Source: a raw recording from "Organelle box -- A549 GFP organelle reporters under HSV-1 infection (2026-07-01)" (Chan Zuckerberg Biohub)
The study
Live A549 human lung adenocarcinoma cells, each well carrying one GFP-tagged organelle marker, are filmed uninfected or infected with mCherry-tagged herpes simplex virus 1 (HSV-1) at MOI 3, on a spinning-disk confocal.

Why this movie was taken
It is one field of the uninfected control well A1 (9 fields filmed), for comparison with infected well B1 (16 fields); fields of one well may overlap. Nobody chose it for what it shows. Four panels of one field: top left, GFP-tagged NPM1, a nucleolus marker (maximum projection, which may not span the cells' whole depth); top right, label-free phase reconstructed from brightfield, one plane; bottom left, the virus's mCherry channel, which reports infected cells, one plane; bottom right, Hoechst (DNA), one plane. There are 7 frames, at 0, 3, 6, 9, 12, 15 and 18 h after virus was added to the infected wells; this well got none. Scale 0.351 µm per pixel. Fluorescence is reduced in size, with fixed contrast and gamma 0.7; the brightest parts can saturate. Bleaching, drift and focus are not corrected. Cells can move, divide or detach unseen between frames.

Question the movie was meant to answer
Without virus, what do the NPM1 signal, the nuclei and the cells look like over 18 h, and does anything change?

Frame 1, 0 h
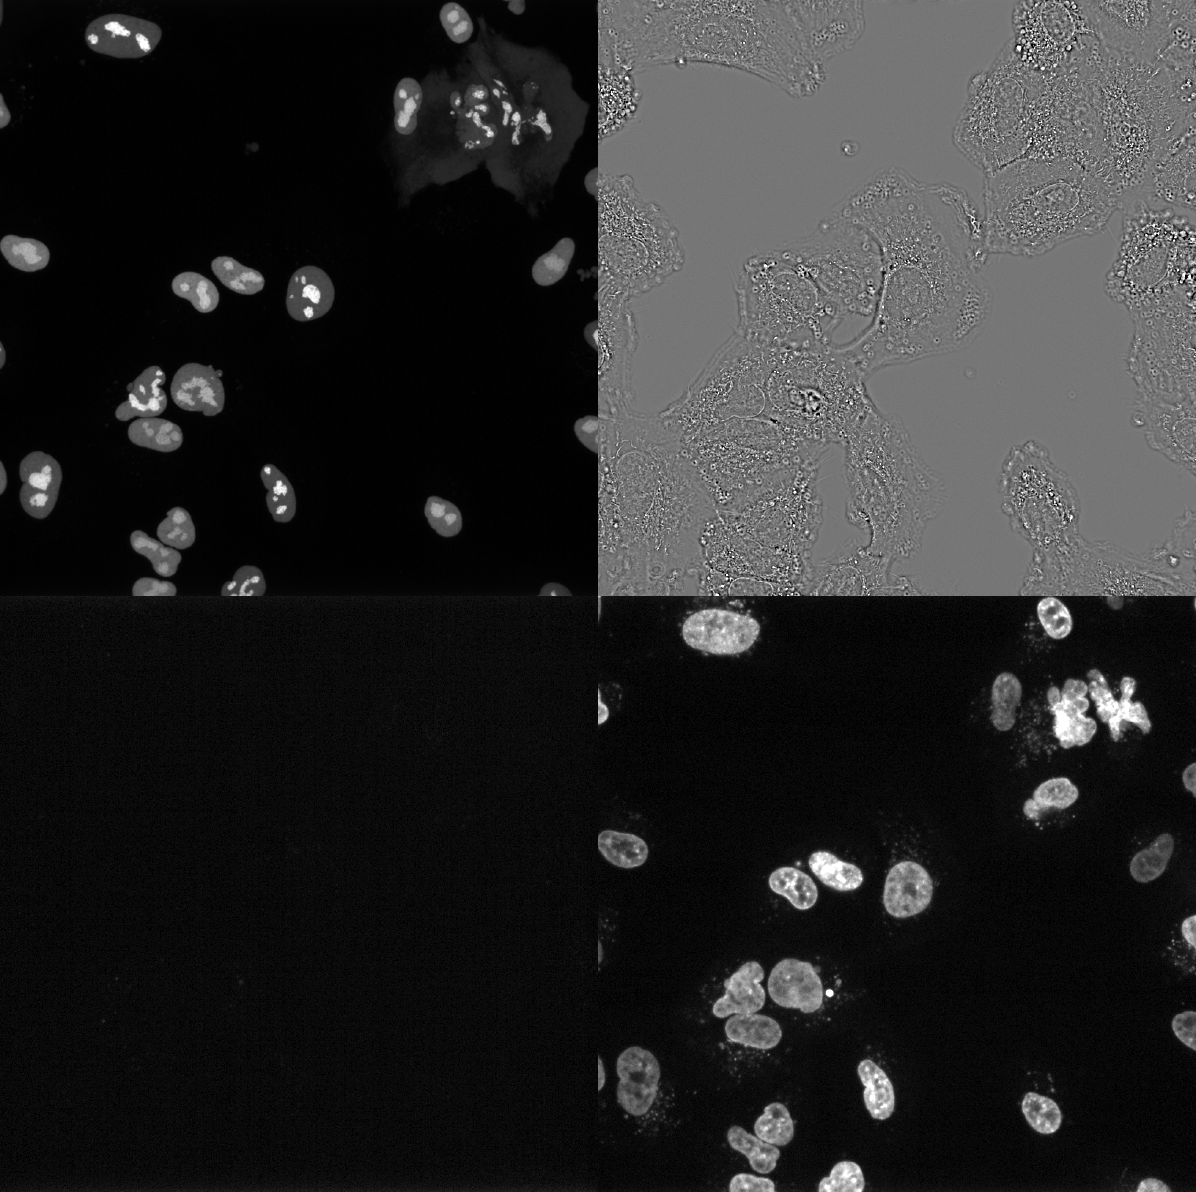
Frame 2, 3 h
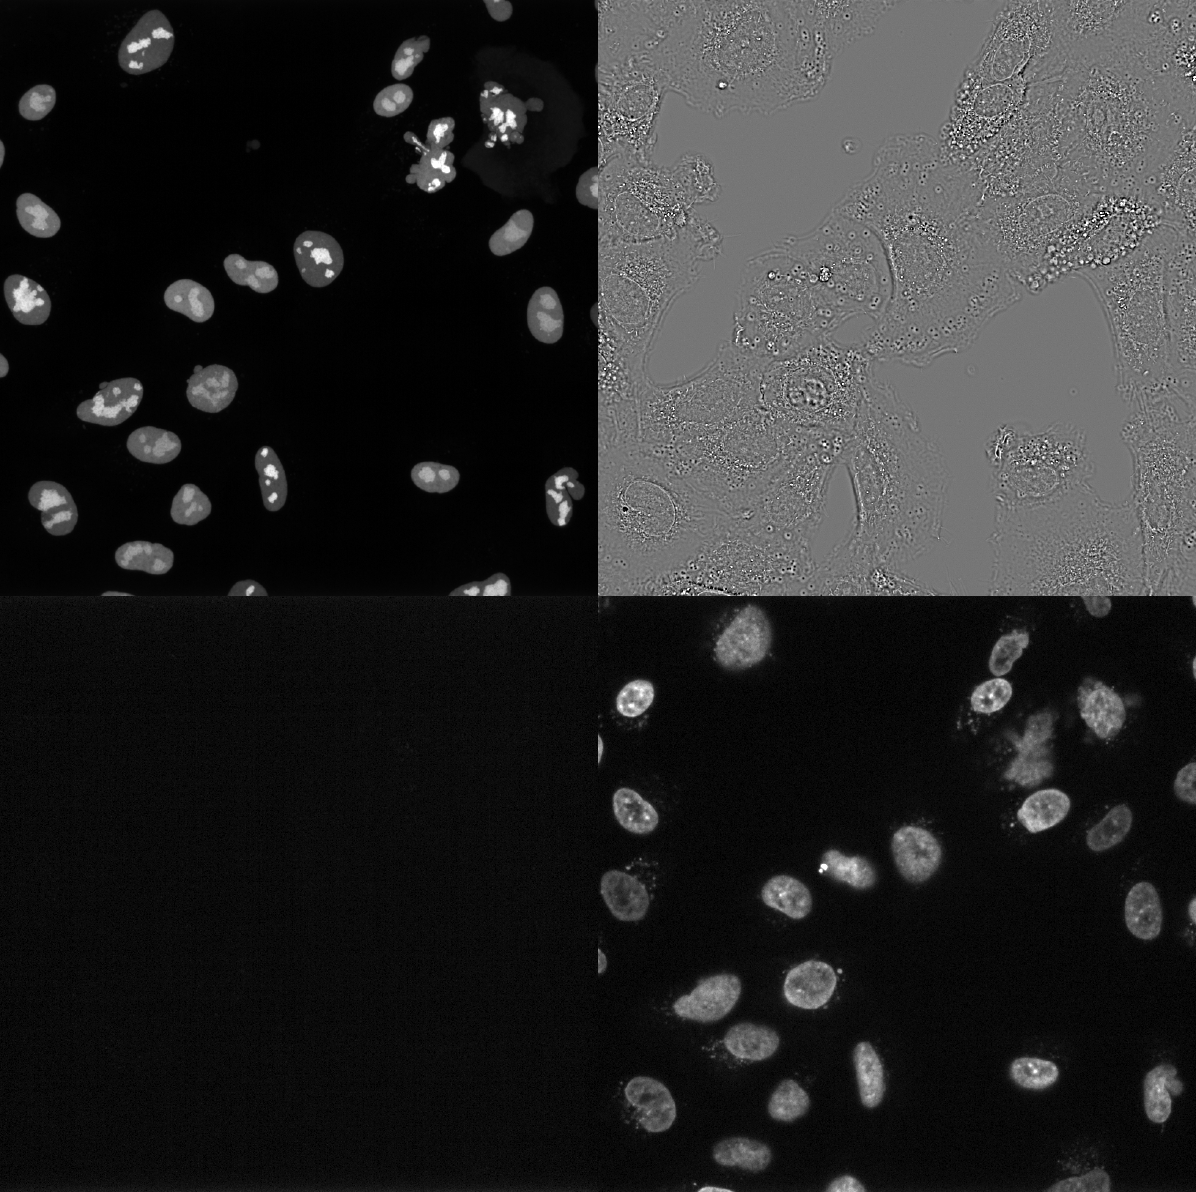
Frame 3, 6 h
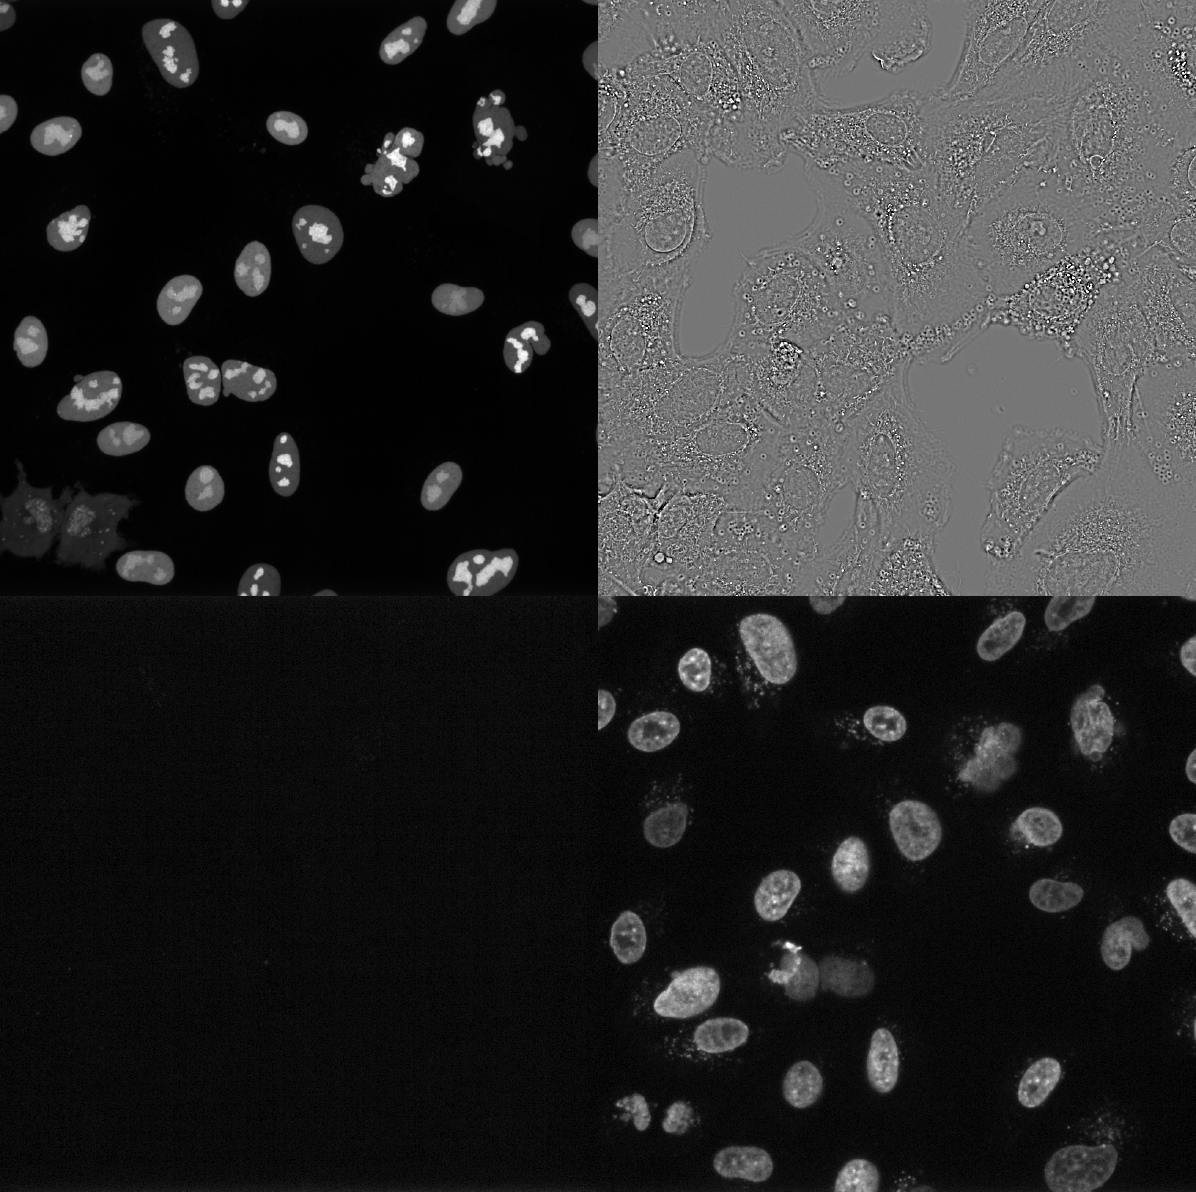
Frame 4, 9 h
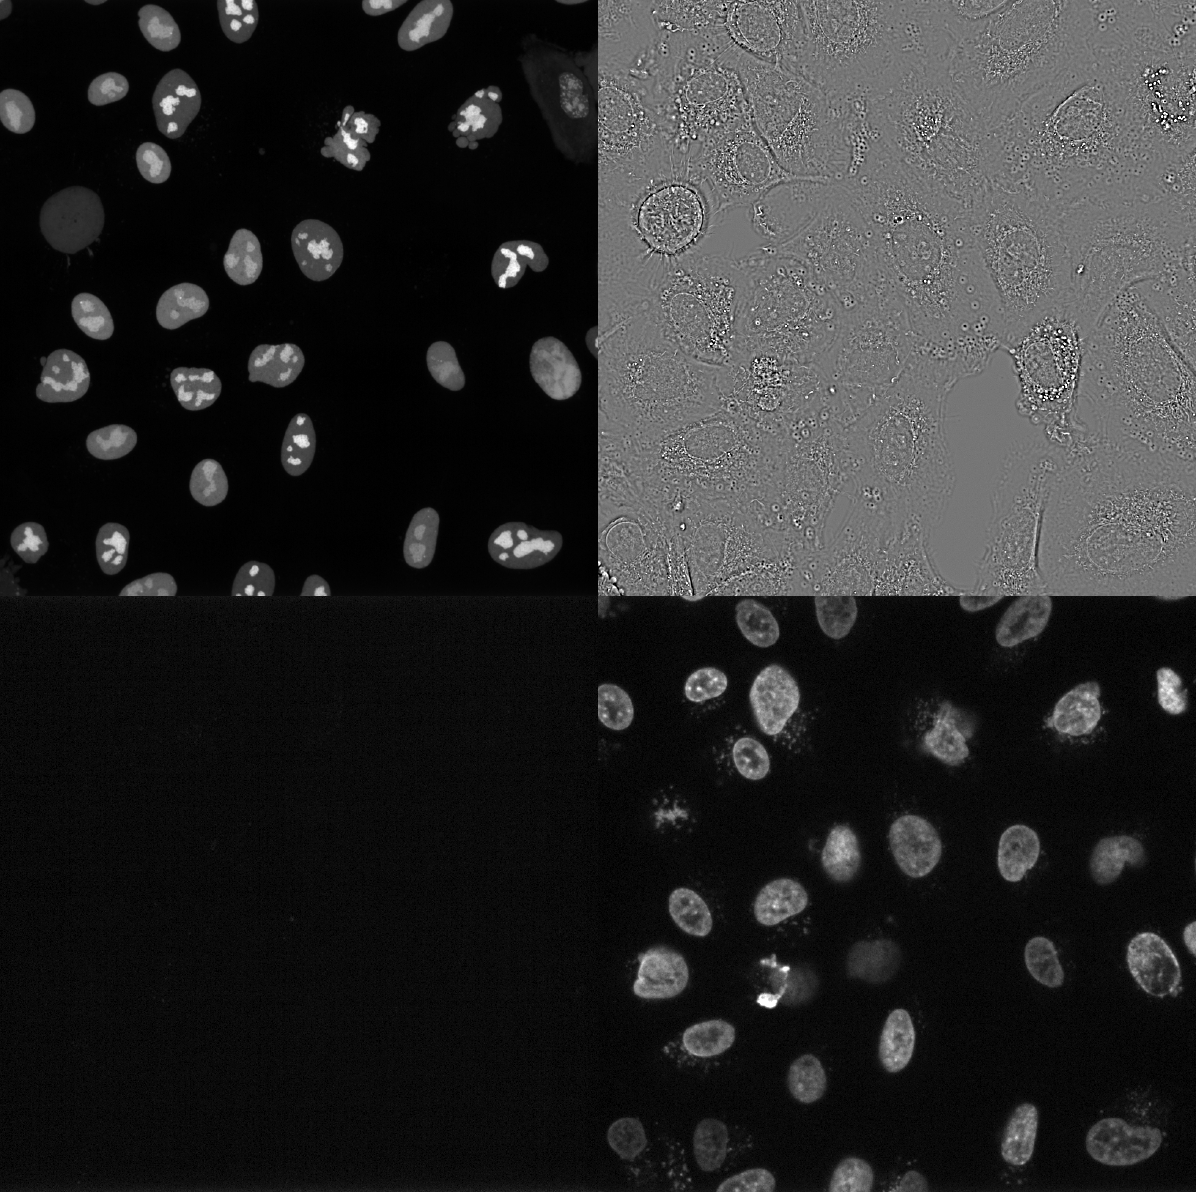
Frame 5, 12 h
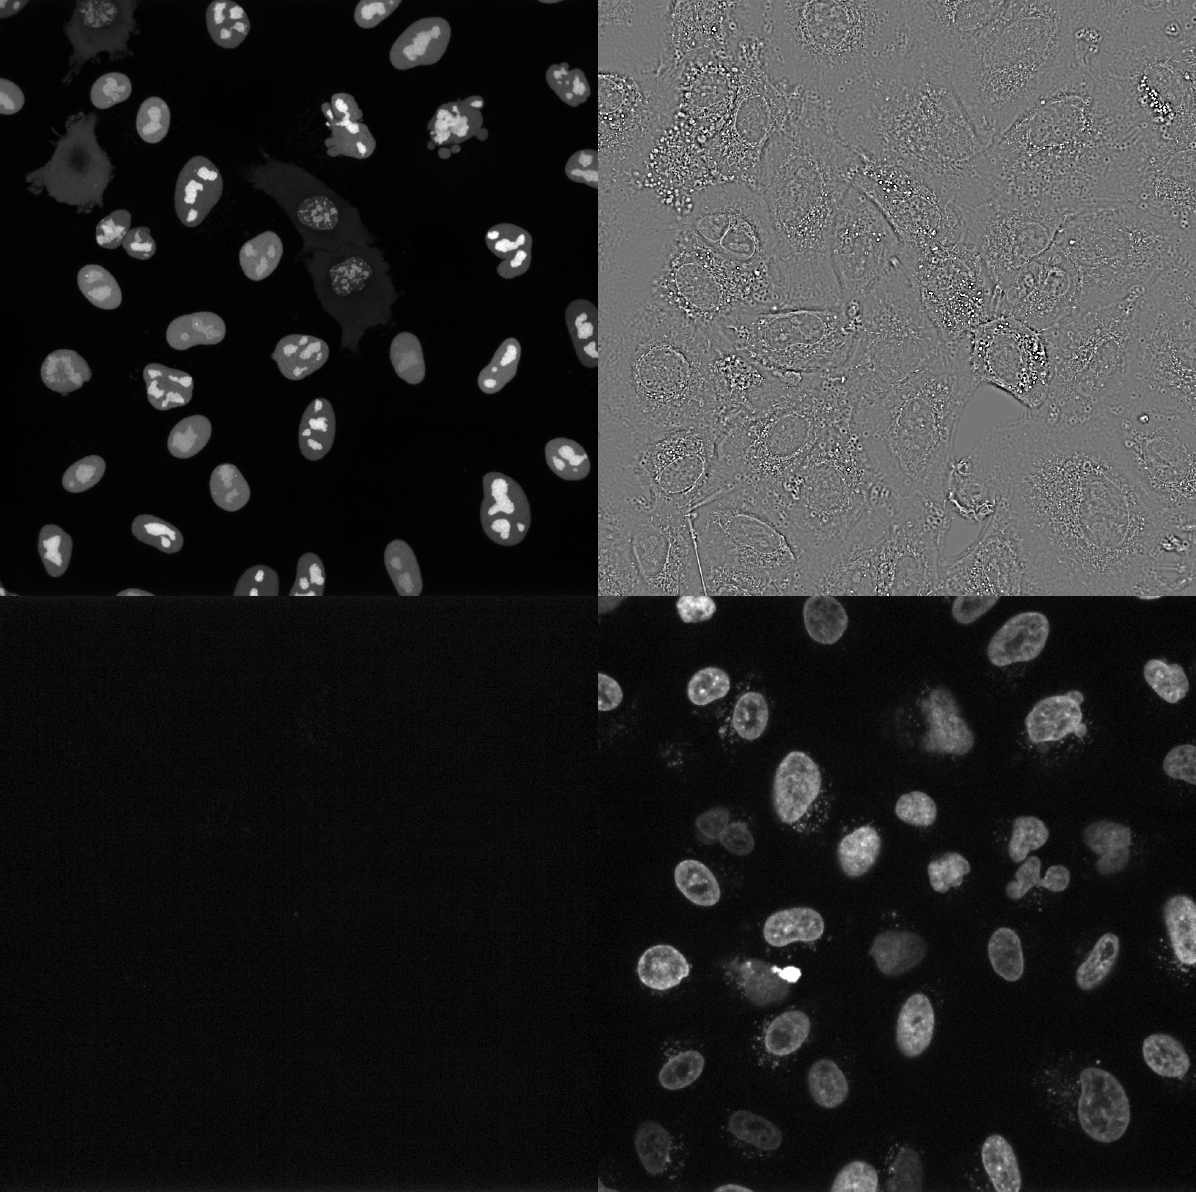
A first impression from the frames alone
A misshapen nucleus passes through a probable division and its daughters are misshapen too. Seen: a lobed nucleus with several NPM1 bodies at 0 h drifts gradually left, stays irregular with small buds at 3-6 h, has a ragged outline and weaker nucleolar contrast at 12 h, and is replaced at 15 h by two lobed nuclei with ribbon-like nucleoli that are more folded at 18 h. Most other presumed daughters become smooth ovals within 3-6 h. Known: the envelope is rebuilt at each mitosis, so an old shape defect should be erased unless its cause persists. Inference: the cause may be heritable here, such as a lamina defect, chromosome imbalance, extra centrosomes or repeated missegregation. The notes described mother and daughters separately; the lineage link is the new point.

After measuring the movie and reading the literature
A lobed nucleus smooths, divides; daughters are lobed
In uninfected lung cancer cells, one lobed nucleus became nearly smooth before it probably divided and its two daughters then appeared lobed, but the family trees available here are too few and too short to tell whether bad nuclear shape is inherited.

The first reader linked a lobed nucleus at 0-9 h with two lobed nuclei at 15-18 h and suggested a heritable cause, since the envelope is rebuilt at each mitosis. Cause cannot be tested here: there is no dense filming, 3D shape or stain for lamins, centrosomes or chromosomes.

The lineage is credible in this one family. The nucleus can be followed to 12 h, its nucleolar contrast falls to the level a neighbour showed just before dividing (1.73 against 1.75), and two full-size nuclei then occupy its place. Mitosis itself was not filmed. The daughters are lobed in two channels (solidity 0.92 and 0.865, then 0.90 and 0.854), the least smooth of 18 pairs at that frame.

The mother, however, did not stay misshapen. She was clearly lobed only at 0 h, touching two neighbours, and her solidity rose from 0.905 to about 0.976 at 12 h, a rise that holds at four thresholds. Part of this is probably the ordinary rounding of a nucleus before mitosis, so it does not by itself dispose of inheritance.

I linked 24 divisions by hand in four control fields of one well. In 23, mother shape just before mitosis did not predict daughter shape (rho -0.13). Two smooth mothers gave lobed daughters (3f, 4a); 4b, deeply cleft, gave smooth ones. Against my reading, the mother's worst earlier frame did correlate with her daughters in 16 strictly linked divisions (rho 0.58, p 0.019), though less without this family (0.49, p 0.066) and weakly in 19 looser links (0.38, p 0.11). Inheritance is therefore neither shown nor excluded.

Sisters resemble each other at first sight (23 pairs, p 0.0012 within movies), but equal age after mitosis could explain this, and it is gone 3 h later without this pair (p 0.32). Sisters farther apart are smoother (18 pairs, rho 0.82); this also holds among pairs more than 25 µm apart (14, rho 0.77), so it does not prove a contact effect. The pair in question lies 13-15 µm apart and seems to share one cytoplasm; binucleation is inferred from one phase plane.

The record says nothing on this. The nearest paper, PMC13672370, already reports misshape lasting over cycles after mitotic slippage and stable shape through normal mitosis. PMC13761373 shows blebs forming within 12 h of mitosis and often reabsorbed. What remains new is one unperturbed example and a weak, unconfirmed correlation. I favour irregularity arising afresh at mitotic exit at about even odds. Interest is low.

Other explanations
1. A persistent cause in the family (lamina, ploidy, centrosomes, softness), about 28%. For: the mother was lobed at 0 h and budded to 9 h; the earlier-frame correlation above; families 2b, 3d (0.922 earlier, daughters 0.92) and 4g (0.93, daughters 0.93/0.948). Against: mother smooth at 12 h; the correlation loses significance without this family; 4b (deep cleft and buds, daughters 0.966/0.978), 2a and 4d (0.934, daughters 0.957/0.946). Not excluded.
2. A faulty mitosis in this division alone (lagging chromatin, bridge, multipolar spindle), about 15%. For: multilobed, apposed sisters. Against: no bridge or micronucleus resolved, but a single Hoechst plane could miss it.
3. Amitotic splitting, or daughters from another cell, about 6%. Against: prophase-like 12 h frame, two full-size nuclei (1424 and 1389 px), neighbours matched by eye. Unresolved against division: summed NPM1 rose from 398 to 862, but display gamma and projection make that test uninformative.
4. Segmentation or projection overlap, about 1%: the lobes are visible by eye in two channels.

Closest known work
Nearest: PMC13672370 (passages opened), EMBO J 2026. Same measures: solidity and circularity of one cell in G2 and the following G1. Shape was stable through normal diploid mitosis; mitotic slippage gave deformed, softer nuclei, and solidity stayed low over several cycles in p53-depleted tetraploid cells. So persistence of misshape across cycles is already in print. Differs: RPE-1, induced slippage, population values; cytokinesis failure gave normal shapes. Left as new here: only one unperturbed A549 example, and an untested link of sister distance with shape.
PMC13761373 (passages opened): MEF blebs form mostly within 12 h after mitosis; half reach mitosis, half are reabsorbed. Mother-daughter shape not seen in the passages read.
PMC4350100 (passages opened): YB-1 loss, misplaced microtubules at telophase and lobulated nuclei in HeLa; a de novo route.
PMC6039982 (passages opened): A549 pedigrees; sister similarity in death mode and vacuoles; lobulated nuclei under toxin; no nuclear-shape heredity in the passages read.
PMC5870926 (passages opened): KPNA7 loss, lobulated nuclei with spindle and lamin defects.
PMC10308086 (passages opened): nuclei rounded just after mitosis, then shaped by the cell.
PMC2222239 (abstract opening only): asks whether nuclear shape passes on in yeast closed mitosis.

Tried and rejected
Early watershed outlines cut bright nucleoli out of dim nuclei or split lobed daughters; redone per nucleus and checked by eye. The touching daughters of 2b at 12 h could not be separated and were dropped from correlations. The 673 objects include some bad outlines, so their low tail is inflated; comparisons use the median only. Links were made by hand (24 divisions) and mothers traced back automatically, with crops inspected; a few long links are unsure. Boosted GFP showed no cytoplasm in these daughters, so binucleation rests on one phase plane. Total-NPM1 conservation was uninformative. My first draft called inheritance unsupported from the pre-mitotic frame alone; the earlier-frame test did not bear that out, so the verdict is now 'cannot tell'. About a dozen correlations were run without correction.

